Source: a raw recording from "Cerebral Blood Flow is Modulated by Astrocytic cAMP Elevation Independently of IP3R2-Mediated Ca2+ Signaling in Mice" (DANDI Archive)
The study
The authors ask whether raising cAMP in mouse cortical astrocytes changes blood vessel diameter, and whether this needs calcium release through the IP3 receptor type 2 (IP3R2). Astrocytes express bPAC, a bacterial enzyme that makes cAMP under blue light, delivered by AAV.

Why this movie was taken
It is one of many recordings, from bPAC mice and controls, of vessels around a 1 s blue-light pulse. Female, about 12 weeks, awake; somatosensory cortex from above, one-photon macroscope. The metadata names an Itpr2 (IP3R2) mutant strain, but the caption does not say whether this mouse is a knockout. Albumin-mScarlet labels blood plasma. Left: fluorescence. Right: smoothed change from the first 14 s, -5% (black) to +5% (white), mid-grey none. Bright lines along both walls mean widening, dark lines narrowing; one of each means movement. Clip 0 to 89.4 s, 150 frames, 0.6 s apart, each averaging 3 raw frames (excerpt: raw frames 255-704 of 1600). Blue light 14.2 to 15.2 s; dimming of all vessels during it is light leak. Sideways shifts were corrected and broad brightness changes divided out. Scale not recorded; astrocytes and cAMP are not visible.

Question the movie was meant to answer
Do surface vessels change in diameter after the blue-light pulse, and if so which, when and in what direction?

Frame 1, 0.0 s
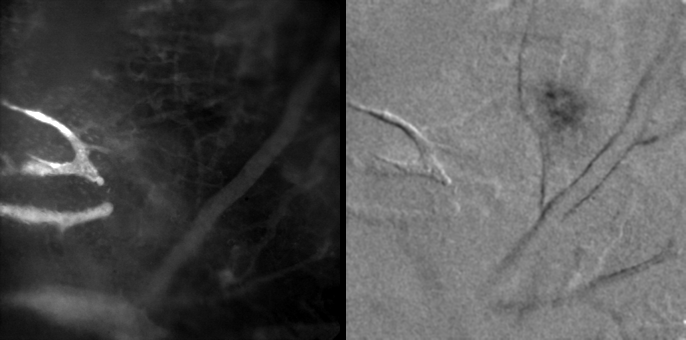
The surface of awake somatosensory cortex is supplied by pial arteries and drained by veins, with a capillary mesh between. Albumin-mScarlet fills the plasma, so each vessel appears as its lumen. Arterial smooth muscle sets diameter by contracting or relaxing; veins have little muscle and change mostly passively. Astrocyte endfeet wrap vessels within the cortex and can release vasoactive signals. Here blue light will make bPAC raise astrocytic cAMP, testing whether that changes vessel tone and, across the study, whether IP3R2 calcium release is required.

Before any light, the vessels are already not at a steady diameter. The broad diagonal vessel carries dark lines along both walls, so it is narrower now than its average over the first 14 s. The thin vessel meeting or crossing it, and a branch below, are also dark along their length, which fits narrowing, though their two walls are not clearly separated. This is probably spontaneous vasomotion or a change in arousal. The diffuse dark patch between them suggests less plasma in a local bed, perhaps around a penetrating vessel. The very bright, blunt-ended vessels show paired light and dark edges, meaning movement; they may be meningeal. Artery and vein cannot be assigned securely from this frame.

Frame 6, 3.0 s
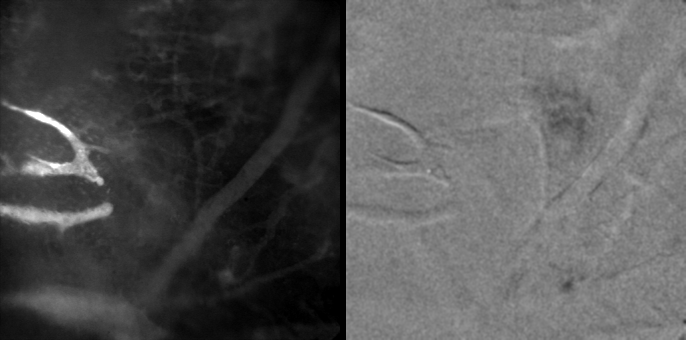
The narrowed vessels relax back toward their average diameter within about 2 s, well before the light pulse, so this change cannot come from bPAC. The thin vessel meeting the broad diagonal one loses its dark line by about 2 s and is faintly bright by 3.0 s, consistent with slight widening past its average. Arterial smooth muscle can relax this fast, so the thin vessel is probably an arteriole in spontaneous vasomotion or responding to a change in arousal.

The broad vessel recovers from about 6% to 1% below its average, unevenly: one wall clears by 1.2 s and briefly brightens while the other stays dark, so part of its signal is sideways movement. The bright, possibly meningeal vessels reverse their light and dark edges between 2.4 and 3.0 s, and the cortical microvessels shift with them, so the whole tissue slid under the microscope as one, probably because the animal moved. The diffuse dark patch outlasts the narrowing, spreading and fading slightly, so it does not simply follow the diameter of the neighbouring vessels. Any later response must exceed this baseline activity.

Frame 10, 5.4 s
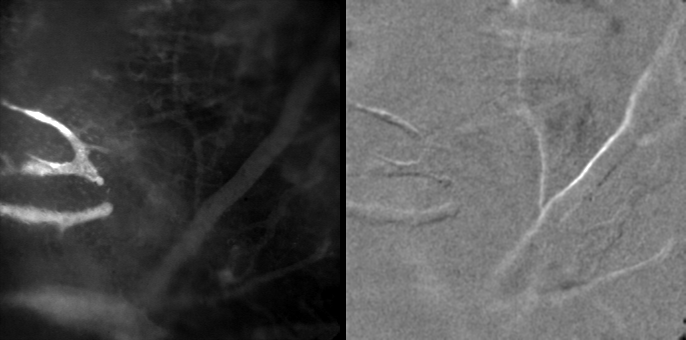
The thin vessel now widens clearly past its average, and others join it, still about 9 s before the blue light, so this is spontaneous dilation. Its bright line strengthens from 3.6 s and extends further from the junction by 4.2 to 4.8 s. The lower branch goes from dark to bright between 3.6 and 4.8 s. The broad vessel follows, about 6% wider than average by 5.4 s. Such a spread fits smooth muscle relaxing across connected arterioles.

The broad vessel brightens strongly along only the wall where the thin vessel meets it; the opposite wall is dark at 3.6 s and still partly dark at 5.4 s. The bright, possibly meningeal vessels return close to their average position at 4.8 s and shift the other way by 5.4 s, yet this line persists, so shared tissue movement does not explain it. The lumen probably expands first toward the side where the thin vessel joins. The tissue is displaced most at 4.8 s, so the animal is moving, and movement or arousal may be driving the relaxation. The diffuse dark patch fades, suggesting its plasma signal is recovering.

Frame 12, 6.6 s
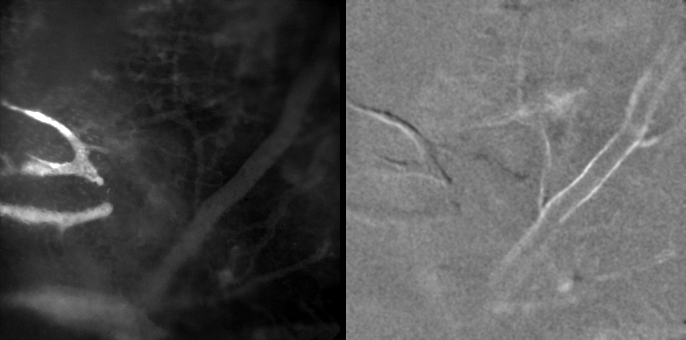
The broad diagonal vessel reaches the peak of a spontaneous dilation, about 10% wider than its average over the first 14 s, still about 8 s before the light. The wall that lagged turns bright by 6.0 s and nearly matches the opposite wall by 6.6 s, so the lumen is now wide on both sides. The stub of a side branch on the far wall brightens too. A swing from about 6% below to 10% above average within 6 s suggests active smooth muscle, so the broad vessel is probably a pial artery; a vein filling passively is less likely.

The thin vessel has passed its peak, its line thinner and fainter by 6.6 s, and the lower branch fades as well. Smaller branches relaxing before their parent would fit dilation conducted upstream. Plasma signal rises beside the thin vessel's upper end, near the former dark patch, perhaps from local filling or a focus shift. The bright, possibly meningeal vessels shift again at 6.6 s, so the animal is probably still moving; body movements are known to dilate cortical arteries (PMC8802326).

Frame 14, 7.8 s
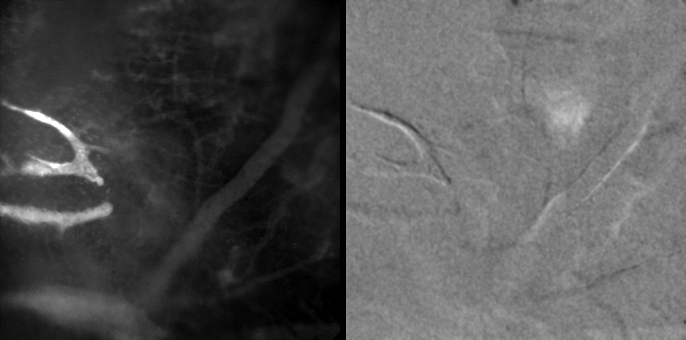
The spontaneous dilation is ending: arterial tone is returning more than 6 s before the light. The thin vessel loses its bright line by 7.2 s and is faintly dark by 7.8 s, and the lower branch passes from bright to dark, so both are probably slightly narrower than average again. The broad vessel follows: above the junction, one wall fades and turns faintly dark while the opposite wall stays bright but thinner, meaning less widening plus some sideways movement. The bright, possibly meningeal vessels keep much the same offset, so a new shift of that layer does not explain the loss. The cycle takes only a few seconds, as expected for smooth muscle.

Plasma signal instead persists and spreads into a rounded patch beside the thin vessel's upper end. As with the earlier dark patch, it outlasts the diameter change, which fits delayed filling of a local bed or a deeper penetrating vessel, though a focus change remains possible. A small branching vessel on the far side of the broad one also brightens, perhaps a venule filling late.

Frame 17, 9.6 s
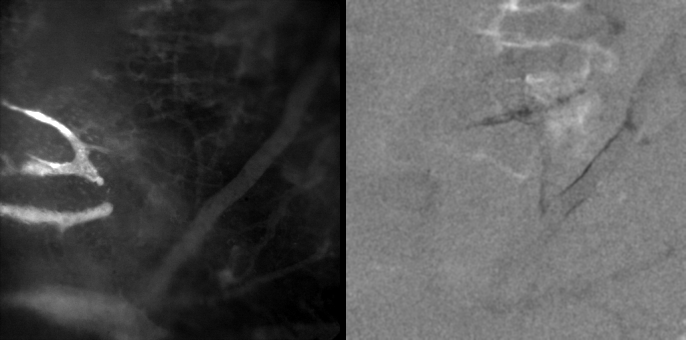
A small group of microvessels abruptly redistributes its plasma, still about 5 s before the light. Between 7.8 and 8.4 s several short, winding vessels brighten around the former patch while one slanting vessel among them darkens across its width. Such opposite, unpaired changes in neighbours suggest rerouted flow or altered red-cell packing, since red cells displace labelled plasma; a brief plug or an unequal split of red cells at a branch could do this. Narrowing of the dark vessel is also possible. The tissue settles back to its average position in the same step, so a small focus change may contribute. Further loops brighten by 9.0 s, and the first ones weaken by 9.6 s. The upper part of the rounded patch fades with them, supporting local filling there, but its lower part keeps brightening.

The arteries are constricting again. By 9.6 s the thin vessel is dark, and the broad vessel's near wall above the junction is clearly dark, with a short dark stretch on its far wall. The possibly meningeal vessels hold their average position, so their movement does not explain this.

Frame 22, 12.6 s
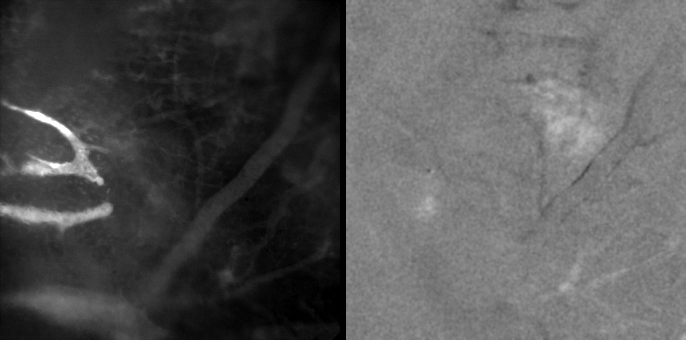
The arteries are now held in a mild constriction that is starting to ease, about 1.6 s before the light. Both walls of the broad vessel are dark at 10.2 s, while the possibly meningeal vessels stay nearly still, which supports true narrowing. The near wall then fades unevenly through 12.6 s, and the far wall is much weaker, so some sideways displacement remains. The thin vessel stays slightly dark. The lower branch instead turns from dark to bright, so it no longer follows the thin vessel and may not share its tone.

The microvessel disturbance was brief: the slanting vessel has largely recovered by 10.8 s, as if red-cell flow had normalised. Some formerly bright upper loops become dark, then fade toward average, possibly because red cells displaced plasma as they returned. The rounded patch nevertheless brightens and spreads toward the broad vessel, weakening the earlier link to those loops; slow deeper filling or a focus change could explain it. The pre-light baseline remains unsettled.

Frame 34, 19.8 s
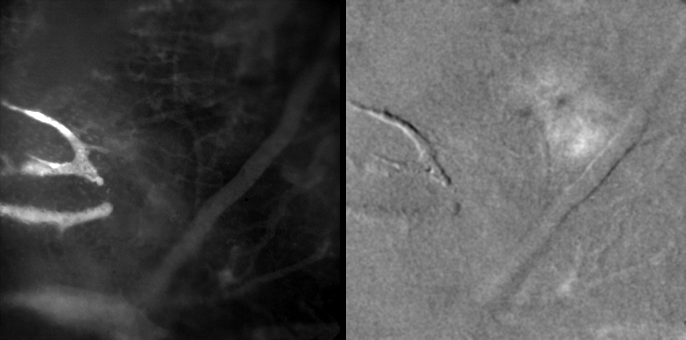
By about 5 s after the light, the surface vessels show no diameter change that stands out from their spontaneous activity. The broad vessel had already swung from narrowing to brief widening before the pulse: by 13.8 s its near wall and a short stretch of far wall near the junction are bright, and it is about 3 to 4% wider. The weaker bright lines at 15.0 s are the end of that cycle, not a response to light. By 16.2 s the far wall is dark and the thin vessel has a dark line along its length, which fits a short constriction of about 3%. It resembles the one at 9.6 s and could be vasomotion or an arousal or light-evoked startle.

From 17.4 s the broad vessel's near wall is bright and its far wall dark, mainly sideways displacement, and the thin vessel shows weak paired edges. The whole tissue shifts slightly at 15.0 to 15.6 s, so the animal probably moved. cAMP made by bPAC probably needs seconds to build up and act, so a later response remains possible. The plasma patch brightened before the light and persists, with small dark spots that may be penetrating vessels.

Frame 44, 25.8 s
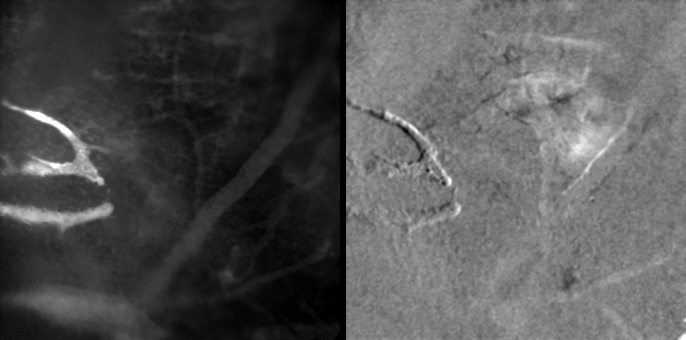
Between about 5 and 11 s after the light, the probable artery runs through one more small cycle of tone, with no sustained change. It is about 4% narrower than average at 20.4 s, 2% wider at 22.2 s and 4% narrower again at 24.6 s. The lower branch brightens strongly at 21.6 to 22.2 s and turns faintly dark at 24.6 s, so the two share the cycle, which fits vasomotion better than a building cAMP effect. A bright near wall and dark far wall accompany much of it, so sideways displacement is mixed in; the far wall is darkest at 25.2 s, while the near wall is bright.

The thin vessel brightens along its length by 25.2 s, and by 25.8 s the broad vessel is slightly wider than average, perhaps the start of another dilation. All structures step sideways together at 25.8 s, including specks fixed to the camera. That step is realignment rather than movement of the animal, and it gives the microvessels their light and dark edges. The knot beside the lower branch loses plasma signal from 24.0 s, before the step, so realignment does not explain it. The plasma patch persists.

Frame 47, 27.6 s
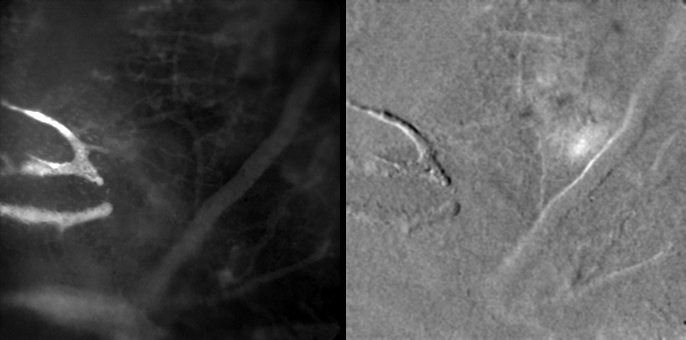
The broad vessel, probably an artery, widens to about 4 to 5% above average between 26.4 and 27.0 s, about 12 s after the light. By 27.0 s it has bright lines on both walls near the junction, which sideways displacement alone would not give. At 27.6 s its near wall brightens along a much longer stretch while the far wall falls back, but all structures step sideways together in that frame, so one wall is exaggerated and the other hidden; the lumen itself is already slightly narrower than at 27.0 s. The thin vessel is bright at 26.4 s and fades by 27.0 s, ahead of its parent, and the lower branch stays bright throughout.

This strengthens the earlier hint of mild widening. The delay would fit cAMP acting through a slow astrocyte signal, but spontaneous dilation before the light looked similar and was larger, so persistence will matter. The core of the plasma patch holds steady while the microvessel lines around it fade, which suggests that much of their signal came from displacement.

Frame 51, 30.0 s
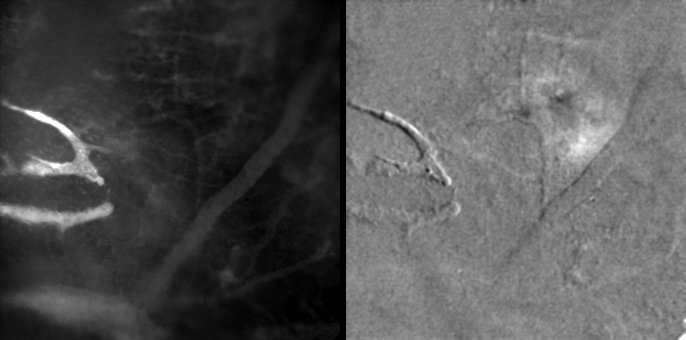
The widening seen around 27 s does not last. By about 15 s after the light, arterial tone is returning, so the earlier reading of a beginning response now looks more like another spontaneous vasomotion cycle. The broad vessel is back at its average diameter by 28.2 s: its near wall fades and its far wall turns dark, while the possibly meningeal vessels keep the same offset through 29.4 s, so movement does not explain the loss. The thin vessel and lower branch lose most of their bright signal in the same step. At 30.0 s the thin vessel and the broad vessel's near wall are dark, and the lumen is about 3% narrower than average, which fits mild constriction. All structures step sideways together just then through realignment, so the change of each single wall is less certain.

One short microvessel in the upper mesh brightens at 28.2 to 28.8 s and fades by 29.4 s, perhaps a brief plasma-rich gap between red cells. The plasma patch holds steady, so it still does not track arterial diameter.

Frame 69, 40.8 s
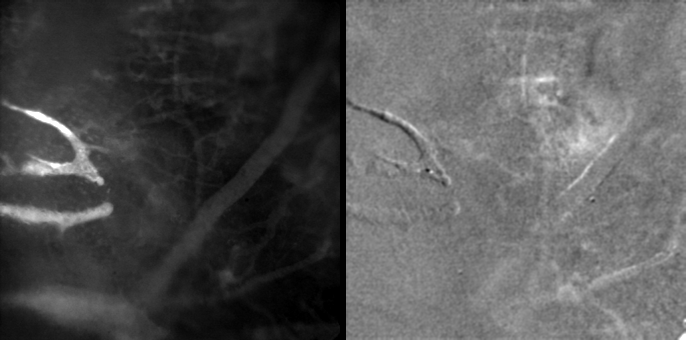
The probable artery runs through further cycles of tone 16 to 26 s after the light, which fits ongoing vasomotion better than a sustained cAMP response. Both walls of the broad vessel are bright from 31.2 to 33.6 s, when it stays about 3 to 5% wider than average. By 35.4 s its near wall turns dark together with the thin vessel and a side branch on the far side, and at 36.0 to 36.6 s both walls are dark and it is about 5% narrower. A small widening of about 2% follows at 38.4 s, then narrowing of nearly 4% at 40.2 s, and the near wall brightens again at 40.8 s. The possibly meningeal vessels only drift slowly meanwhile, supporting real diameter changes.

The peaks are unevenly spaced, but cycles of several seconds lie within the vasomotion band of 0.05 to 0.25 Hz described in awake mouse cortex, where such activity is intermittent (PMC12361817). The lower branch is dark at 35.4 to 36.0 s and bright at 38.4 s with the broad vessel, suggesting shared tone.

One short microvessel stays bright from 31.2 s, probably the one that flickered earlier. Fewer red cells may be entering it, perhaps because flow is slowed or diverted, though a focus change is possible.

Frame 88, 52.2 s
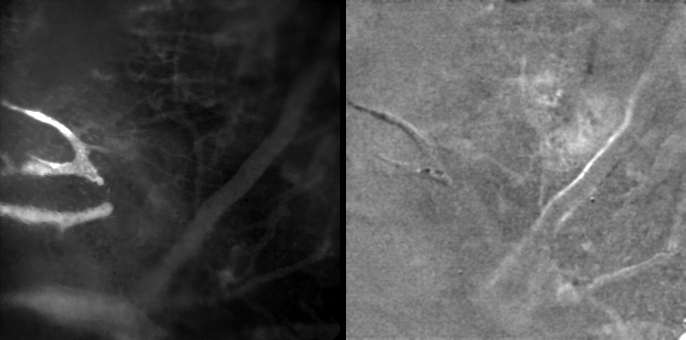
The probable artery dilates twice in this interval, with a quiet spell between. The first dilation peaks at 41.4 to 42.0 s, about 27 s after the light, when both walls are bright, the lumen is about 7% wider than average and the lower branch and far-side branch brighten too; it is over by 43.2 s. From 43.8 to 51.0 s the diameter barely changes, staying about 2% below average, with a dark far wall and weakly bright near wall that mostly report a small sideways displacement. At 52.2 s, about 37 s after the light, the vessel is again about 7% wider. Its near wall brightens along nearly its whole length within about 2 s, joined by the far wall near the junction, while the lower branch brightens in the same step and the thin vessel does so faintly. The tissue is nearly still, so smooth muscle relaxation across connected arteries is likely, with the lumen expanding mainly toward the side where the thin vessel joins.

The quiet spell shows that the rhythm is intermittent. Arousal or vasomotion could explain both dilations; a slow cAMP effect would need them to persist.

The short microvessel has dimmed partly, as if some red cells had re-entered it, while the plasma patch persists.

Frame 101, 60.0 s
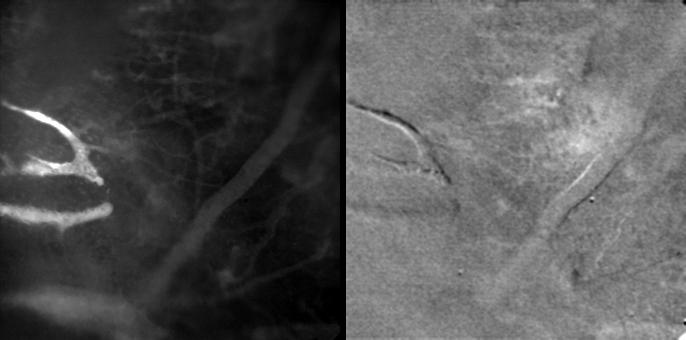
The dilation seen at 52.2 s collapses within about 2 s, so it was a brief cycle and not a sustained cAMP response. By 53.4 s the broad vessel's near-wall line has faded and shortened, its far wall and side branch have turned dark, and the lower branch is near average again. Arterial smooth muscle has probably regained tone. The far wall is darkest at 55.8 to 56.4 s, when the lumen is about 4% narrower than average. It rebounds abruptly at 57.0 s to about 2% wider, with a strongly bright near wall and a bright lower branch, and ebbs to slightly below average by 60.0 s.

The tissue is nearly still until 58.8 s and is displaced briefly at 59.4 to 60.0 s, so the animal probably moved only at the end and did not cause the rebound. The knot beside the lower branch turns dark from 54.6 s and is dimmest at 57.0 s, about 12% below its early brightness; local plasma loss, narrowing or a focus change could explain it. The plasma patch persists throughout, still independent of arterial diameter.

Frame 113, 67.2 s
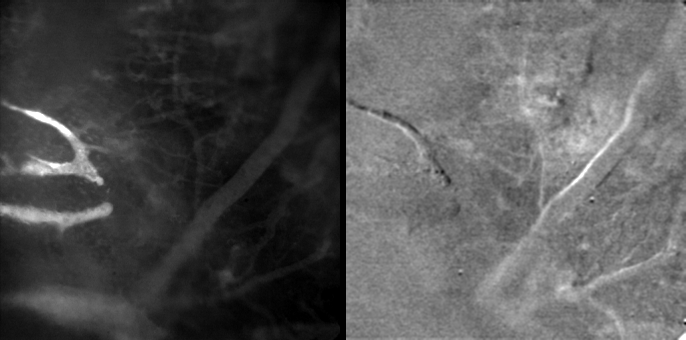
The probable arterial network first tightens slightly, then relaxes abruptly about 52 s after the light. Between 61.2 and 63.6 s the broad vessel's far wall darkens while its near wall fades almost to average, which fits mild narrowing on top of a sideways offset. Recovery starts weakly on the near wall by 64.8 s. Between 66.0 and 67.2 s that wall brightens along nearly its whole length and the far wall's dark line shortens, so the lumen is probably widening. The thin vessel, the lower branch and an offshoot of it brighten in the same step. The possibly meningeal vessels hold nearly the same offset from 62.4 s, so this looks like smooth muscle relaxing together across connected vessels.

The dilation resembles the one at 52.2 s, so arousal or vasomotion remains likelier than a delayed cAMP effect unless it lasts. The knot beside the lower branch starts brightening on one side by 64.8 s, before the branch does, perhaps through plasma refilling or local displacement. The plasma patch persists.

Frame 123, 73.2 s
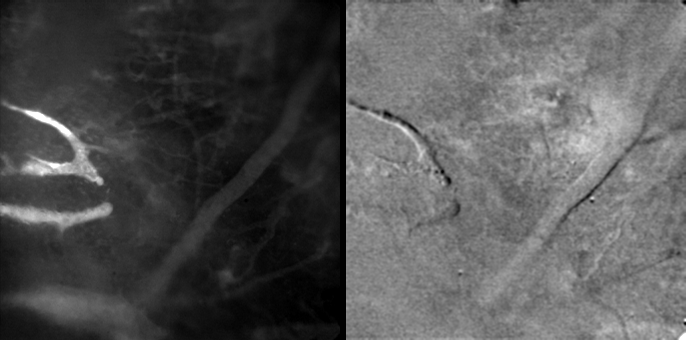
The dilation of the probable arteries peaks at 67.8 s, when the broad vessel is about 8% wider than average, and is then lost, so by 58 s after the light there is still no sustained widening to suggest a cAMP effect. Most of the diameter is lost within about 2 s and the rest more slowly. The smaller vessels lead slightly: the thin vessel and lower branch fade by 69.0 s, and the lower branch reaches average by about 70 s and is dark by 73.2 s. The broad vessel's near wall stays bright for longer, while its far wall and side branch darken from 69.6 to 70.2 s. By 73.2 s the far wall dominates and the lumen is about 5% narrower than average, a clear constriction with some sideways displacement added. The possibly meningeal vessels change offset only slightly, so movement does not explain the sequence.

The final part of this decline is slower than the collapse after 52.2 s, as if smooth muscle were re-contracting gradually. The broad lumen stays slightly bright across its width even as its edges retreat, perhaps from a higher plasma fraction or a focus change. The knot stays bright until 72.0 s, outlasting the lower branch, so its signal does not simply follow that vessel's diameter. The plasma patch persists.

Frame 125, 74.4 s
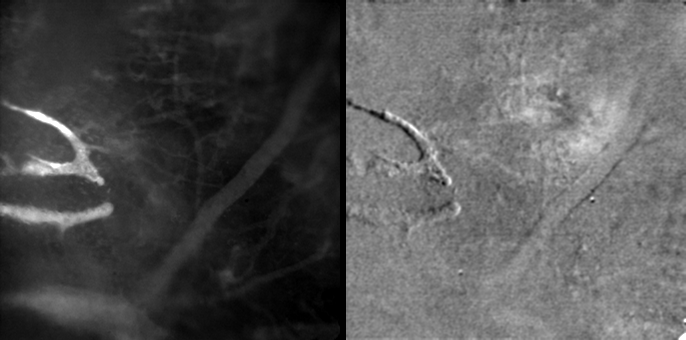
The probable artery is still constricted about 59 s after the light and only begins to ease: it is about 5% narrower than average at 73.8 s and 4% narrower at 74.4 s. The bright, possibly meningeal vessels reverse their edges abruptly between these frames, but all structures step sideways together and most of that step is shared with specks fixed to the camera, so it is mainly realignment and gives little evidence that the animal moved. The step thins the broad vessel's dark far-wall line and almost clears its side branch, while a faint dark line appears along the lower near wall. Dark signal on both sides fits true narrowing, now seen without the sideways offset.

The smaller arterial branches return to near average, as if their smooth muscle were relaxing ahead of the broad vessel, and the knot fades into the background, so none suggests a delayed cAMP dilation. One branching microvessel in the mesh brightens only at 73.8 s, perhaps as a plasma-rich gap between red cells passed. The plasma patch persists.

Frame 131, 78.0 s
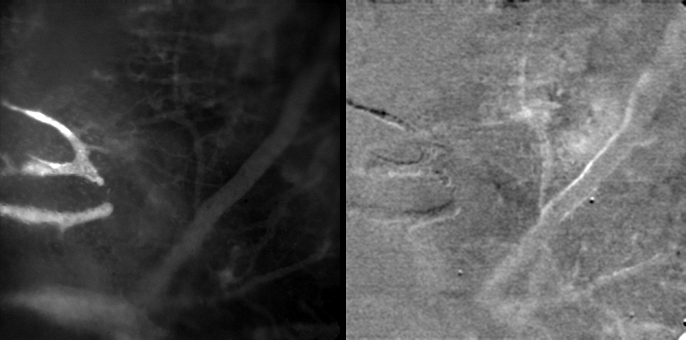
The probable arterial network dilates together about 63 s after the light, most of it within the last 1.2 s, taking the broad vessel from about 2% narrower to 7% wider than average. The broad vessel's near wall brightens weakly from 75.0 s while its far wall stays dark until 76.8 s. By 78.0 s both walls are bright, the near one strongly, and the far-side branch brightens too. The thin vessel brightens from about 76.8 s and the lower branch from 77.4 s. The possibly meningeal vessels flip their offset at 76.8 s, back at 77.4 s and again at 78.0 s, yet the far wall changes from dark to bright between 76.8 and 78.0 s, when their offsets match. Smooth muscle relaxation therefore explains this better than movement.

The tissue also moves relative to the camera in these frames, so the animal is moving as the arteries relax, much as it did during the dilation before the light. Coming about 11 s after the 67.2 s dilation, this is more likely arousal, movement or vasomotion than delayed cAMP, though these frames cannot exclude the latter. The plasma patch persists.

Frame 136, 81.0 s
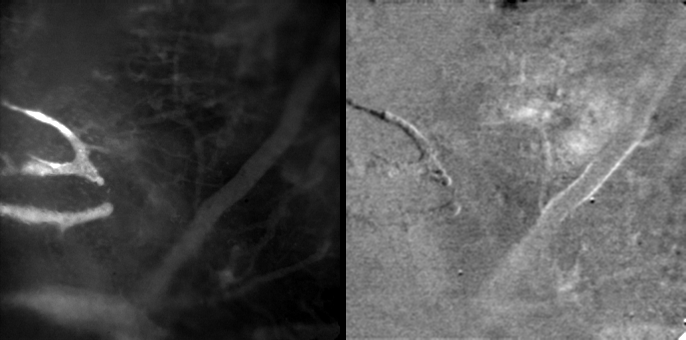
The probable artery stays dilated for about 3 s and is widest at 79.8 to 80.4 s, roughly 65 s after the light, when both walls are bright along a long stretch, the far-side branch brightens and the lumen is about 10% wider than average. That is the largest dilation since the light, but it only equals the one at 6.0 to 6.6 s before it. At 78.6 to 79.2 s the near wall alone dominated. The bright line then passes from near to far wall, the same order as in the dilation before the light. The cortical microvessels and the possibly meningeal vessels shift together, so this passage belongs to the broad vessel itself, which seems to expand first toward the thin vessel's side.

By 81.0 s the near wall has faded above the junction, and the thin vessel and lower branch have nearly lost their bright signal, as if smooth muscle in the smaller vessels were regaining tone first, as at 69 s. This dilation outlasts the one at 52.2 s, but it again accompanies movement of the tissue, which favours arousal or movement over sustained cAMP action. The plasma patch persists as the branches fade, and a spot where the thin vessel's upper end meets the mesh brightens.

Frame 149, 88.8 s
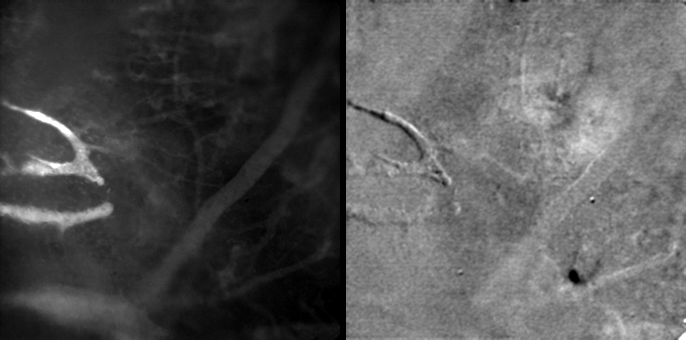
The probable arteries regain most of their tone and then hold nearly steady, about 2% wider than the early average at 88.8 s, about 74 s after the light. This small excess follows the dilation at 80 s and is well within the earlier swings, so the excerpt shows no sustained diameter change to suggest a cAMP effect. Both walls of the broad vessel fade toward average by 85.2 s, brighten together at 86.4 s, then fade, the far wall first. The possibly meningeal vessels nearly hold their offset, so the matched walls fit a small true dilation, probably vasomotion. The thin vessel is weakly bright again at 83.4 s and at 86.4 s, when the broad vessel is slightly wider too.

The knot beside the lower branch loses plasma signal strongly from 84.6 s and is about a quarter dimmer by 88.8 s. Its neighbours stay sharp, so refocusing is unlikely to explain it; red cells packing into it, a stalled plug or local closure are possible. The lower branch beside it brightens only as much as in its ordinary cycles, so it does not show that flow was rerouted. The plasma patch persists.

